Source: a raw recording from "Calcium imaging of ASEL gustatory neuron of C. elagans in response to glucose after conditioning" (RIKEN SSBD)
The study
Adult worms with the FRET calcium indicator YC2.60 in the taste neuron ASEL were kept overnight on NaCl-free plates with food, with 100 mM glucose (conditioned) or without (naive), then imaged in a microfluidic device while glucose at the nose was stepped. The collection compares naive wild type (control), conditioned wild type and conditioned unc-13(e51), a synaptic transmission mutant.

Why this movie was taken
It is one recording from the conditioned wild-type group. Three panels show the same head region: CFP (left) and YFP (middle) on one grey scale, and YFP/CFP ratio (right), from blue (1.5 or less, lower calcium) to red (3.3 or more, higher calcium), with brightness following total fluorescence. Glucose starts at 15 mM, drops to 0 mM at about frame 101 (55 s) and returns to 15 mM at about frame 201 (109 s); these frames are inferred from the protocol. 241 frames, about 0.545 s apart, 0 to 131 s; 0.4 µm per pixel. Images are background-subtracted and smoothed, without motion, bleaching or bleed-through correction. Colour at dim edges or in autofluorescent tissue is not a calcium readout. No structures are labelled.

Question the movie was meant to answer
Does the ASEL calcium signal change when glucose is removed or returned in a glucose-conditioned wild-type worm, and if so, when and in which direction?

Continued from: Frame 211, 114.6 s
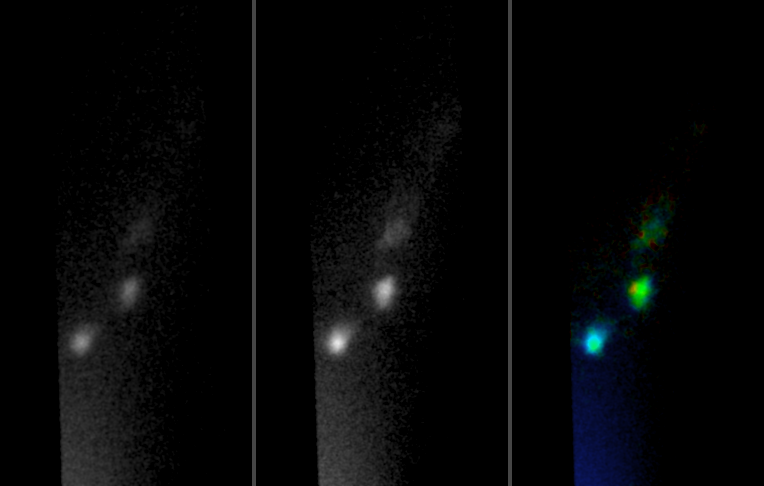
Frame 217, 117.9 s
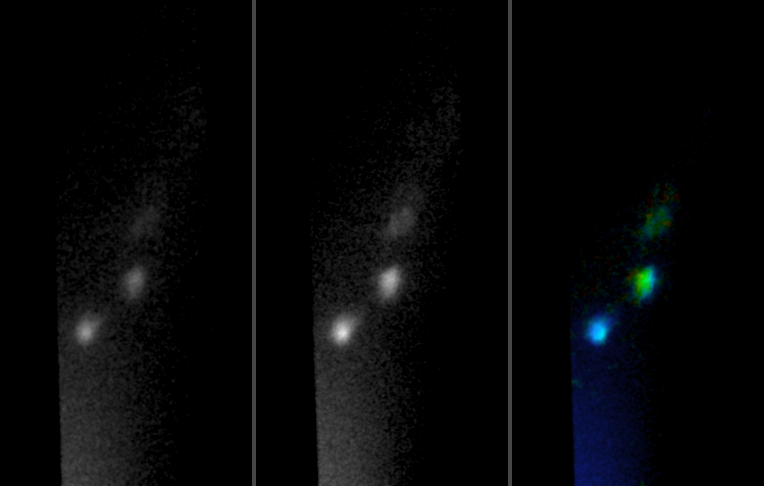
Calcium keeps falling slowly in both bright labelled bodies about 9 s after the inferred return of glucose. The rear body's ratio slips from 2.1 to below 1.9, near the low end of the scale, without rebounding. The body ahead eases from about 2.5 to 2.3, loses its small high patch by 115.7 s and ends with one flank lower.

Pumps and exchangers are probably still removing calcium while entry stays low. CFP in the rear body brightens by about 7% while YFP dims by about 5%, the opposite change expected of a real fall. The head reaches its rearmost point near 115.2 s and then moves steadily nose-ward, and the rear ratio keeps dropping in both directions of travel, so focus is a weak explanation. The lasting, shared decrease strengthens the OFF-type reading, though which body is ASEL remains unsettled.

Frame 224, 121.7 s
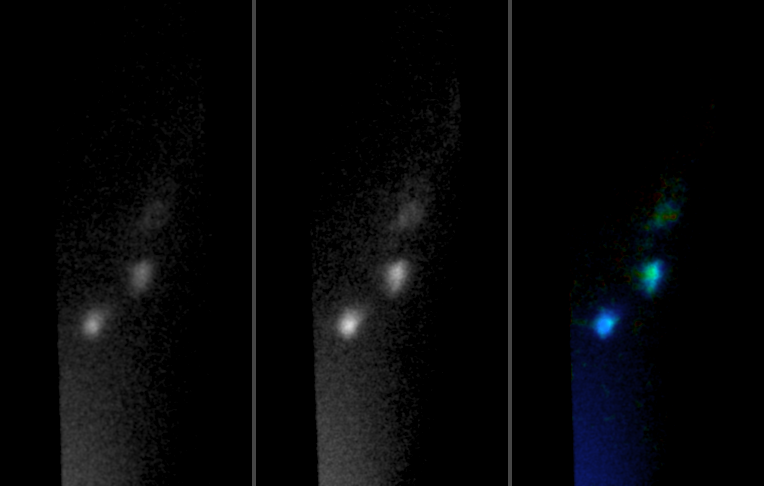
Calcium keeps sinking about 12 s after the inferred return of glucose, and the body ahead is now clearly following the rear one down. Its ratio falls from 2.3 to 2.0, mostly after 119.0 s, as the high flank shrinks and is largely gone by 121.2 s. The rear body slips from 1.85 to about 1.75 by 119 s and then levels off.

Calcium entry has probably stayed low while pumps and exchangers finish clearing, with the body ahead clearing more slowly. CFP ahead brightens as YFP dims, each by roughly 5%, and the head only creeps nose-ward, so a real decline is more likely than motion.

The lasting, shared fall strengthens the OFF-type reading. The rear body now sits below its opening ratio of 2.2 and even below its earlier low of 1.9, which could reflect suppression by returning glucose. Slow YFP bleaching could also lower this late baseline, but the ratio lost only a few percent over the 50 s plateau, so bleaching probably explains just part of it.

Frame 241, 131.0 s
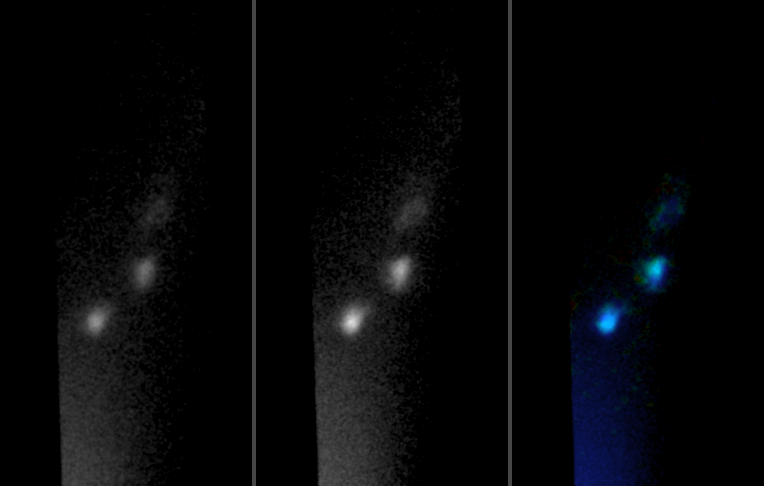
Calcium stays low in both bright labelled bodies to the end of the recording, about 22 s after the inferred return of glucose, so neither rebounds. The rear body's ratio is flat near 1.75. The body ahead eases to about 1.9 by 125.5 s and wavers there, with its high flank partly returning at 126.6 s. After a small early nose-ward shift the head is nearly still, so motion explains little of this.

Calcium entry and clearance have probably reached a new balance at low drive. The levelling off in both bodies argues against steady YFP bleaching as the main cause of the fall, though slow bleaching may still lower this baseline. The spontaneous swings seen before glucose removal are also absent, as expected if returned glucose quiets the activity.

Overall, calcium rises within a frame of the inferred glucose removal, stays up for about 50 s and falls at its return, an OFF-type pattern if either body is ASEL. Cell identity, inferred step times and a single worm limit that conclusion; whether conditioning or synaptic input matters requires comparison with naive and unc-13 worms.

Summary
ASEL's sensory ending at the nose converts taste input into membrane voltage, and depolarisation opens calcium channels (for salt, PMC6401061). YC2.60 reports the resulting calcium as more energy transfer: dimmer CFP, brighter YFP. Here two bright soma-like bodies and a faint structure nearer the nose gave signal. They may be separate cells or parts of one; none can be identified as ASEL.

In 15 mM glucose, ratios fell by 3.8 s and then rose and fell together in all bodies, with highs at 9, 41 and 48-49 s. Calcium rose in both bright bodies between 54.6 and 55.1 s, within one frame of the inferred glucose removal, and reached the top by 57-58 s (ratio about 2.2 to 3.1 in the rear, 2.5 to 3.5 ahead). It then stayed on a nearly flat plateau for about 50 s, with a small gain just before 108.1 s. From 109.7 s, at the inferred glucose return, it fell: half-way by 112.4 s in the rear body and 114.6 s ahead. Both stayed low to 131.0 s. Changing calcium entry, opposed by pumps and exchangers, probably produced these changes; voltage was not measured.

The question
Largely answered for this worm. Labelled calcium rises when glucose is removed (onset 54.6-55.1 s), stays up without it and falls when it returns (from 109.7 s, low to 131.0 s): an OFF-type pattern. Compare 52.4, 59.5, 97.2 and 131.0 s. CFP and YFP move in opposite directions at both steps (about -20% and +11-14% in the rise), the head is almost still at each onset, and the autofluorescent tissue does not respond. The removal time is inferred, but in four of five other recordings examined (one naive, one conditioned, two unc-13) the ratio also turns up in the same frame. The main limits are that ASEL is unlabelled, though both candidates agree in direction, and that spontaneous activity is common: the fifth recording, a conditioned worm, starts rising early and falls before glucose returns. One worm cannot show what conditioning does.

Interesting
1. All labelled bodies change together, at both steps and in the spontaneous swings before removal (correlation about 0.84 between the bright two). They may be one cell, share input or electrical coupling, or each sense glucose or the flow switch. Confidence is high that they covary and low about why. Cell-specific markers, glucose-to-glucose switches and an osmotic control would help.

2. The rise may not need fast synaptic input. In one unc-13 recording with a quiet baseline, the ratio climbs from about 2.4 to 4.6 at removal; the other also rises, but after spontaneous events of similar size. Confidence is low to moderate from so few worms, and unc-13 loss would not remove gap-junction coupling. Group averages and gap-junction or neuropeptide-release mutants would test this.

3. The pre-removal swings are not obvious on the plateau. Drive may become steady, or the indicator may be near its ceiling. Confidence is high for the flat signal and low for the cause; another conditioned worm shows large dips without glucose. A lower-affinity indicator could separate these.

4. Both bodies end below their opening levels, with the one ahead falling about 2 s later. Returning glucose may suppress calcium below its earlier baseline, and clearance may differ between bodies. Confidence is good for the lag and moderate for the undershoot, since slow bleaching could contribute a little. Repeated steps and a no-switch recording would test both.

